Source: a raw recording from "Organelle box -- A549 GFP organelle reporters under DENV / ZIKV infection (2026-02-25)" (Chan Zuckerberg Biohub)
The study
Live human lung adenocarcinoma cells (A549), each well carrying one GFP-tagged organelle marker, were imaged every 6 hours on a spinning-disk confocal in two uninfected wells, a Dengue-virus well and a Zika-virus well. The collection allows organelles and cell shape to be compared between conditions.

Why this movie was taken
It is one uninfected control field (well A3) of 17 control fields with this marker, and was not chosen for what it shows. Two grey panels show the same field. Left: GFP-tagged NCLN, a marker for endoplasmic reticulum, as a maximum projection that may not span the cells' whole depth; shown reduced in size, with fixed contrast and gamma 0.7, so the brightest parts can saturate. Right: label-free phase, one plane, reconstructed from brightfield. Scale 0.352 µm per pixel. There are only 4 frames, at 0, 6, 12 and 18 h after the first, so cells can move, divide or detach unseen between frames. No correction for bleaching, drift or focus was added. Fields of one well may overlap and are not independent replicates.

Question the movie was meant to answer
Without virus, what do the NCLN-GFP signal, the cells' shape and their number do over 18 h, as a baseline for the infected wells?

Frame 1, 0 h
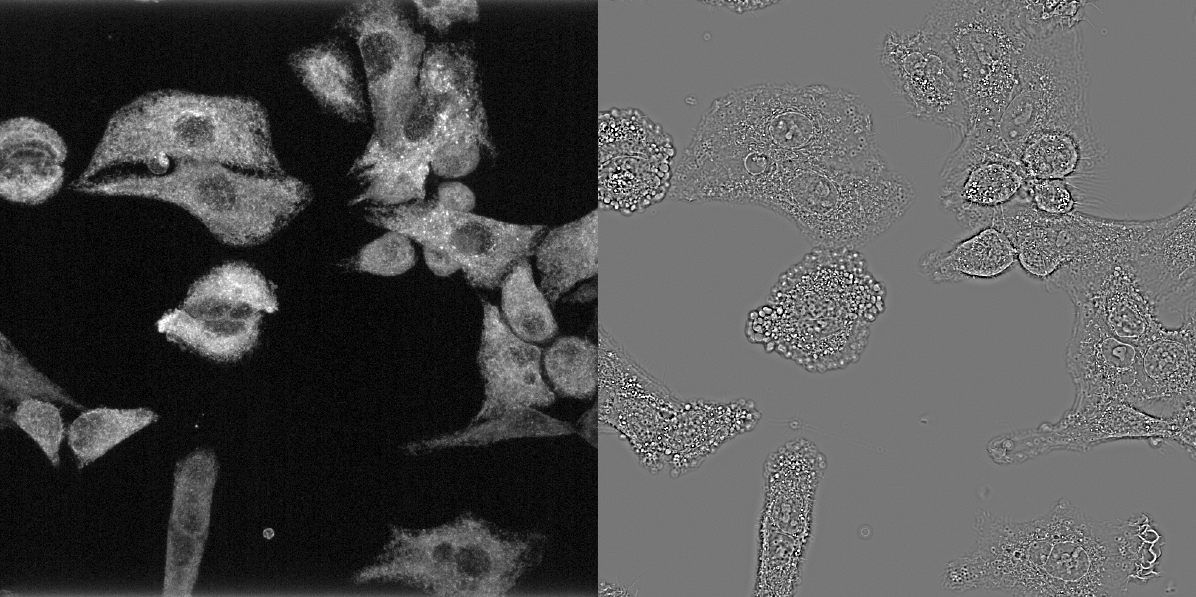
These A549 cells carry GFP on NCLN (nicalin), an endoplasmic reticulum membrane protein. In other work, nicalin partners with TMEM147 and NOMO at the Sec61 translocon, where ribosomes insert multi-spanning membrane proteins. The ER is continuous with the nuclear envelope and spreads along microtubules, so NCLN-GFP shows how far this membrane extends. Dengue and Zika viruses build their replication sites from ER, and this uninfected field tests how much ER, shape and cell number vary without them.

The cells are sparse and mixed in shape. Flat, spread cells, such as the adjoining pair in the close-up, fill their cytoplasm with a fine, granular ER that thins toward the margin and leaves the nucleus dark, as expected for a membrane marker. Several rounder cells sit against the spread cluster; they may be nearing or leaving mitosis, or only loosely attached, and one frame cannot say which. Below the pair, a compact cell or pair of cells packs bright ER around several nuclear profiles, with a knobbly, vesicle-rich surface in phase. It could be newly divided daughters, a multinucleate cell or a stressed one. Its brightness probably partly reflects thickness, because projection stacks more ER per pixel.

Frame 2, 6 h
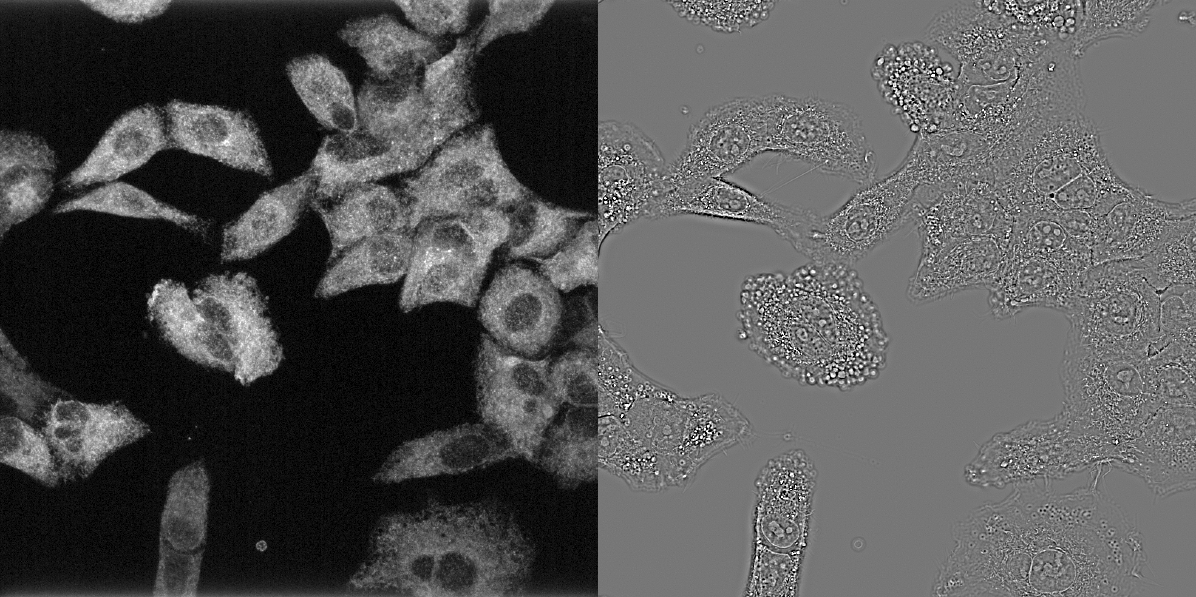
The uninfected cells are dividing and respreading, so cell number and shape change a lot without virus. The two large flat cells, about 1,300 µm² each, are gone. Their place holds two joined cells, a slender one below and perhaps the spindle cell nearer the cluster, each only about 500 µm². Division of both parents is the likely reason, though no mitosis was caught and migration could contribute. Each smaller cell already has ER around a single clear nucleus.

The round cells by the cluster have been replaced by flat, polygonal neighbours. This favours cells re-attaching, probably after mitosis, over cells detaching. At the lower right, a cell with two nuclear profiles at both times has spread by at least a fifth in view, and its NCLN signal is about a tenth dimmer, probably because its ER is now thinner in depth.

The compact, vesicle-rich body has also begun to spread, by about a quarter, and its ER still forms two offset lobes with nuclei between them. A tightly joined pair fits that layout at least as well as one multinucleate cell. Blebbing comes and goes in other cells: a knobbly round cell at the field's edge has put out a smooth lamella, while a small cell above the cluster now looks rounded and blebbed where a flatter one lay at 0 h.

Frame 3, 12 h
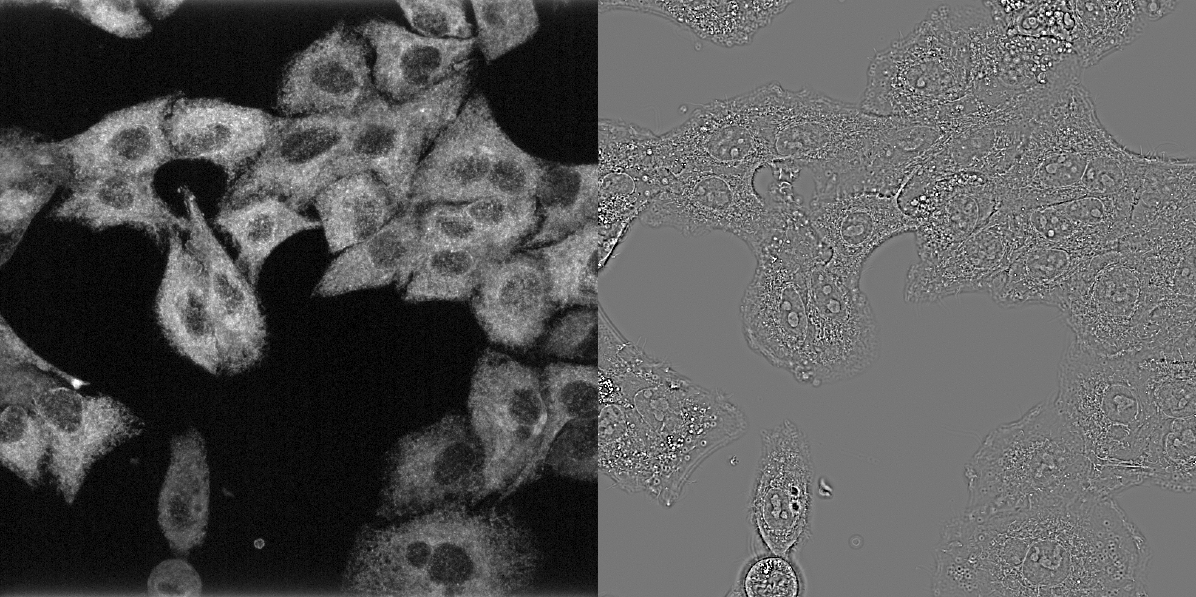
The uninfected cells are knitting into a more continuous sheet, which now covers nearly half the field. The two joined cells, the slender cell below them and the main cluster have spread into contact around a small remaining gap, probably through lamellipodial spreading and new cell-cell junctions. On the cluster's side a cell with a long, dark nucleus has moved up to the gap. ER spreads with the cytoplasm and stays out of the nuclei, with no new clumps of NCLN except one bright tip on a process at the lower left.

The compact, vesicle-rich body now appears as two flatter cells, each with one nucleus, divided by a clear boundary and sending tapered processes toward the gap. A tightly joined pair is therefore the best reading, though an unseen division is possible. Its knobbly surface has smoothed, as has that of a similar cell on the cluster's upper edge, so the blebbing was probably reversible rather than a sign of death.

Below, one of two stacked cells has probably rounded up for mitosis. It is about 19 µm wide, and its NCLN leaves only an irregular central zone instead of a smooth round nucleus, as expected when ER is cleared from the spindle and chromosomes (PMC9066052). Loosened attachment alone would not explain that zone. The large cell at lower right still has two nuclear profiles.

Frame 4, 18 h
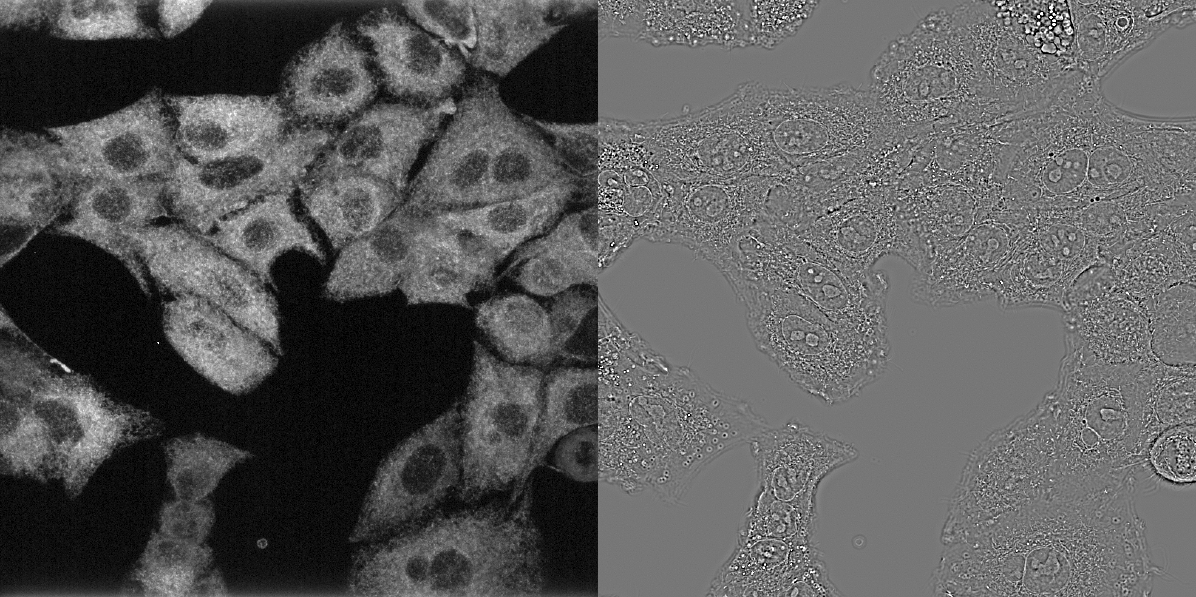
The uninfected cells have all but closed the gap and drawn the tight pair into the sheet. The gap was filled mainly by the cluster cell with the long nucleus, whose nucleus advanced about 28 µm, nearly 5 µm/h if it is the same cell. The pair's upper partner now lies along its neighbours with the other behind it, so the pair has turned as well as joined, probably by crawling and forming junctions. Their nuclei look less dark than their neighbours' and than their own at 0 and 6 h. Those nuclei were dark when the pair was more compact, so thickness alone is a poor explanation; ER lying over the nuclei or a changed projection depth could account for it.

Below, the round cell is gone and the stacked pair has become a column with at least three nuclear profiles. This favours mitosis over detachment, with two daughters respreading, though an arriving cell could also explain it. Another cell has rounded at the right edge; its NCLN leaves an irregular central zone, so it is probably already in mitosis. In the upper right of the sheet a cell shows two similar, touching nuclei with no visible boundary, perhaps a binucleate cell. The lower-right cell still has two unequal nuclear profiles.

NCLN stays finely granular around the nuclei, apart from a bright strand on a cell margin at the lower left. Uninfected ER therefore changes mainly with cell shape and spreading, so infected wells need comparison at matched shape and crowding. One blebbed or vacuolated cell persists at the upper edge, so such stress-like shapes can occur without virus.

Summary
NCLN-GFP follows the ER membrane, which surrounds the nucleus and thins toward the cell margin. As A549 cells round, divide, spread and crawl, this ER is redistributed with the cytoplasm. At 0 h the cells were sparse and mixed in shape, with rounded cells beside a spread cluster. By 6 h flat, polygonal cells had replaced the rounded ones, and cells of about 500 µm² stood where two flat cells of about 1,300 µm² had been, probably through division and respreading, with migration possible. By 12 h the cells had joined around a small gap, and a compact, blebbed body had flattened into two mononucleate cells. By 18 h a cell from the cluster, its nucleus advancing about 28 µm, had filled most of the gap, and the pair had turned and joined the sheet. A rounded, probably mitotic cell at the lower edge at 12 h was followed by a column with at least three nuclear profiles at 18 h, when another probable mitosis stood at the right edge. NCLN stayed mostly finely granular and outside most nuclei, while its apparent brightness probably varied with cell thickness.

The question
Partly answered. Without virus, the NCLN signal remains a granular, perinuclear ER pattern at all four times and forms no persistent large clumps, apart from a small bright strand on one cell margin at 12 and 18 h. Mean signal over the cells falls by about 8%, as it does by 8 to 12% in two other control fields; spreading or bleaching could cause this. NCLN-covered area rises from 32% to 40, 48 and 56% of the field, and in the two other controls from 32 to 51% and from 45 to 69%. Cell shape changes most between 0 and 12 h, from sparse, partly rounded cells to flatter, connected ones, and the sheet tightens by 18 h. Nuclei in view rise from roughly 28 to 35 by 6 h and to just under 40 by 18 h, but this is a hand count, cells cross the edges and no cytokinesis was caught, so it is not a growth rate. Brightness cannot be read as NCLN amount, given projection, thickness, possible saturation and uncorrected bleaching. By eye, one dengue field shows compact, bright ER masses beside nuclei by 12 h that are not seen here, but a few fields cannot define normal variation or a virus effect.

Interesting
1. The compact, blebbed body at 0 and 6 h became two smooth, flat cells by 12 h. A knobbly cell at the left edge smoothed by 6 h, and a cell above the cluster apparently became blebbed by 6 h and flat again by 12 h. Reversible cortical blebbing is likely, and its appearance after 0 h argues against slow first attachment as the only cause; replacement by other cells is less likely. Minute-scale imaging with a membrane dye, a death dye and a myosin inhibitor would test this.

2. The lower-right cell shows two unequal nuclear profiles at all four times, each with its own outline in phase. It may be binucleate or carry a large micronucleus after faulty division. A second cell at the right keeps a smaller dark profile beside its nucleus throughout, and a third shows two similar, touching nuclei from 6 h on. I am fairly sure of the profiles but not of their origin. A DNA dye, lamin staining and lineage tracking would separate these, and their frequency should be counted in infected wells.

3. Several cells in the upper cluster have bright NCLN-GFP puncta at 0 h that are much less evident from 6 h; the brightest fell from about 49 to 20, while fainter ones did not fall by then. They could be ER whorls, ER being degraded in lysosomes, or autofluorescence. I am moderately sure of the change, though focus or cell turnover could contribute. Untagged controls, a lysosome marker and z-stacks would test it.

